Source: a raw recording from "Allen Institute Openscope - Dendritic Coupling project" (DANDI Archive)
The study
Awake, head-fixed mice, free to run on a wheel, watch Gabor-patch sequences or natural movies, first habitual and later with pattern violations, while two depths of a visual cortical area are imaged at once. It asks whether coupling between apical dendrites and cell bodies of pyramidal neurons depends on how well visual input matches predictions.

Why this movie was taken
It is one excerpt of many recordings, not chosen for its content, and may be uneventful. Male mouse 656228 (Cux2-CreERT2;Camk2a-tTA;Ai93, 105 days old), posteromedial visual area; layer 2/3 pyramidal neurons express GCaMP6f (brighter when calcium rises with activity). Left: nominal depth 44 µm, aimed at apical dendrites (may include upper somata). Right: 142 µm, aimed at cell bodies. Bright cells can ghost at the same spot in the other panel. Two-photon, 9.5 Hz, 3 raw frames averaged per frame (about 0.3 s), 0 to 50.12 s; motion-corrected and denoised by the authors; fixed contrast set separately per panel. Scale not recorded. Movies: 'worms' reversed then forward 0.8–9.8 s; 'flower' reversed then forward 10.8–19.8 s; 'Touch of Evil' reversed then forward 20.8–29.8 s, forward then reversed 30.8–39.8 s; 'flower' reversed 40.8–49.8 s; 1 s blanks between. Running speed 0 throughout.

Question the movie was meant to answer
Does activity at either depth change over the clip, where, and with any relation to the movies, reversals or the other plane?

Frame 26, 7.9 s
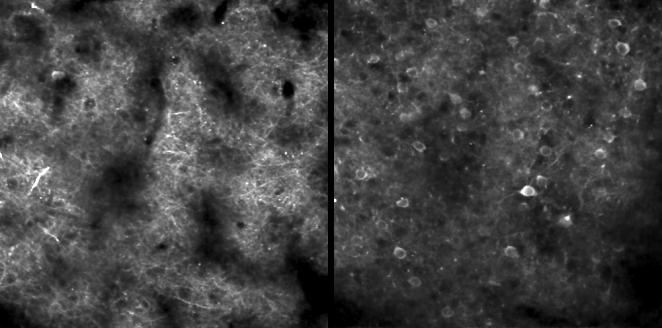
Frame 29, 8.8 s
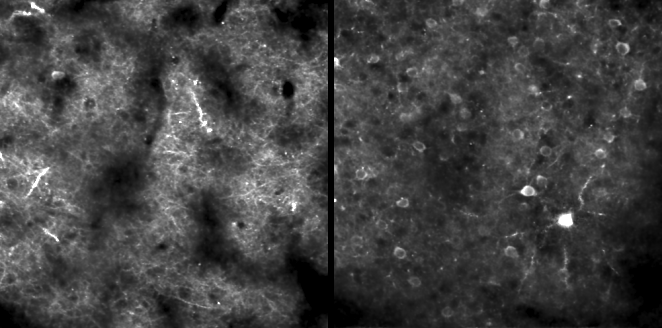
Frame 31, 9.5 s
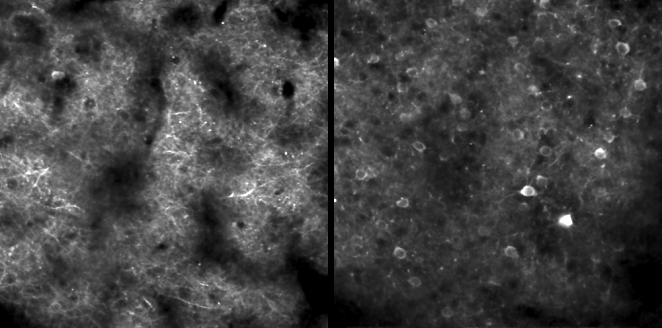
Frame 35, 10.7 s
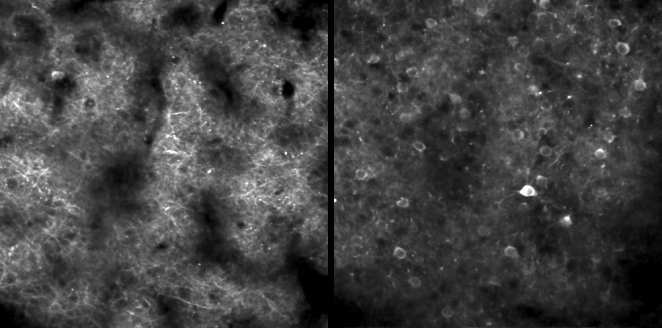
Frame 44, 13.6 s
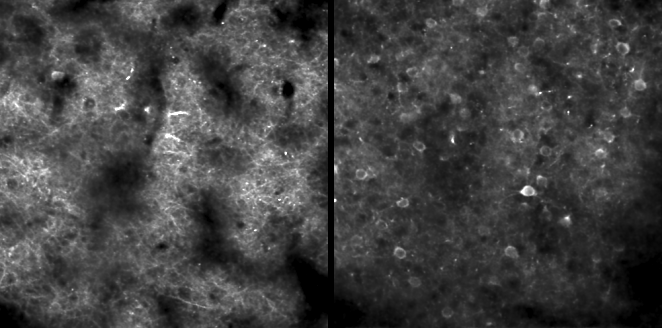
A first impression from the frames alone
One soma and one shallow process fire about 8 s into all five movie presentations. Seen: the margin process lights from about 7.9, 18.6, 28.4, 38.5 and 48.5 s. The edge soma is strongly raised at about 8.8, 19.2, 29.0, 39.4 and 49.2 s. Title and play direction differ between presentations, so a shared scene is unlikely, and every event precedes the nominal movie end. Inference: the pair may code elapsed time or expectation of the end, follow arousal, or run on an intrinsic rhythm of about 10 s that happens to match the cycle. The edge soma also fires at other times, so the margin process is the more selective element. Three other recordings gave no consistent late-movie pattern, so this may be a property of one or two cells, or chance.

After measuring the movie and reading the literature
Dendrite repeats each movie cycle; phase differs between days
In one recording from a mouse visual area, one dendrite and one neuron lit up in all five movie cycles about 8 seconds after the listed start, but on another day the same dendrite lit up about 2 seconds after it, in only two of five cycles, so a code for time in the movie is not supported and the listed movie times need checking.

What cannot be tested comes first: without screen timestamps, movie frames, grey screen, pupil or the whole session, the cause of these events stays open.

The observation is real. In posteromedial visual cortex of a still mouse, one shallow process at the field margin lights in 5 of 5 movie cycles and at no other time. Its half-rise is 7.53-7.63 s after listed onset in four cycles and 7.17 s in the first; the second event is weak. One deep soma cut by the other edge follows one to two frames later in 5 of 5, with other events besides. These are the two most repeatable of 163 regions (0.85 and 0.80; 99% null 0.64). Motion is at most 0.05 pixel. Averaging three frames blurs timing by about 0.3 s, and denoising could smooth but hardly create dendrite-shaped events. The excerpt's attached movie windows, however, could produce the number "8 s".

The idea of elapsed time or expected ending is not supported. The same process was re-found in two further sessions. In one it fires in 2 of 5 presentations, plus a weak third, at about 7.1 s. In the other it fires in 2 of 5 at 1.9 s, with nothing at 7-8 s. In that session other regions shift too: 34 of 53 have an event pair at +4.4 s, against 18 at zero and 20 expected (population p=0.015). In the first session the shift cannot be told from zero (21 of 38 against 25 of 38).

A timing or title error is my leading explanation, at about one in two. In 2 of 5 natural-movie clips, including another mouse, a population sequence repeats 20 s later for about nine seconds, through the listed blank and across differently titled presentations (0.36 and 0.41; off-lag maxima 0.14 and 0.22). Against it, no offset tried makes titles predict recurrence in those two clips. In the session where the process fires at 1.9 s, titles do predict recurrence in the listed windows (0.14 against 0.01), best at -4 s (0.19 against 0.04), and not at the process phase. So a single small clock offset is insufficient, and movie onset as trigger is only a guess. The boundary fit of 7.6 s in this clip is suggestive, but the same method gives a phase in the Gabor control.

A response to some scene or transition under correct labels remains possible, at about one in four.

The nearest known result is sparse, precisely timed, gain-variable movie episodes in V1 (PMC8397750). Stimulus-evoked timing in PM is also described (PMC13496207). What is left is a two-element case in one clip, seen across listed titles, and a practical warning to verify stimulus times before reading movie phase from these excerpts.

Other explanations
Correct labels; cells answer a scene, transition or violation that falls at different times on different days (about 0.25). For: titles predict recurrence in nominal windows in rec_15985042, weakly in rec_15984970. Against: in main the phase is the same over all listed titles and directions, and recurrence crosses the nominal blank.
Elapsed time or expectation of movie end (about 0.1). For: 5 of 5 in main, about 7 s in rec_15984970. Against: 1.9 s in rec_15985042 with nothing at 7-8 s; silent in 3 of 5 presentations there and in 2 of 5 in rec_15984970.
Intrinsic ~10 s rhythm (about 0.08). For: regular spacing; no grey-screen test. Against: phase kept across silent cycles; recurrence near multiples of 10 s in 4 of 5 natural-movie clips including another mouse (comb rank 1-3 of 32; rank 24 in the fifth, 20 in Gabor).
Arousal or running (about 0.05). Running is 0 in main, but present in rec_15985042; pupil unavailable.
Motion, edge or display (<0.01). Pure chance in main (<0.01).

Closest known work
Nearest: PMC8397750 (opened, passages): mouse V1 cells answer repeated natural clips with sparse, precisely timed episodes, stable in time, variable in gain over weeks. Same: few precise events, variable gain, seen over days. Differs: V1, one identical clip. Left as new: in one PM clip the event recurs over presentations listed under different titles and directions, and its listed phase changes between days.
PMC13496207 (opened, passages): PM and parietal cells in passive mice carry elapsed time through stimulus-evoked dynamics, not prediction. Same area and layer; brief audiovisual stimuli and ramps, not a sharp event.
PMC10192216 and PMC10860604 (opened, passages): related project, other stimuli.
PMC10619982 (abstract only): movie-fields in visual and hippocampal areas.
PMC10781645 (abstract only): ultraslow entorhinal sequences, tens of seconds to minutes.

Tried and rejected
Claim that a simple clock offset is shown: withdrawn, because titles do not predict recurrence in main or rec_15984104 at any of nine offsets.
Claim that the process marks movie onset: lowered.
Folded panel means for an onset response: main deep panel p=0.009, but the Gabor shallow panel also p=0.041; unusable.
Similarity in nominal windows: weak, and in main not predicted by title. Time-reversed similarity: nothing consistent.
Boundary-phase fit: sharp in main (7.6) and rec_15984104 (6.0), indecisive in two, 0.0 in rec_15985306 and spurious in Gabor.
Movement as cause: rejected.

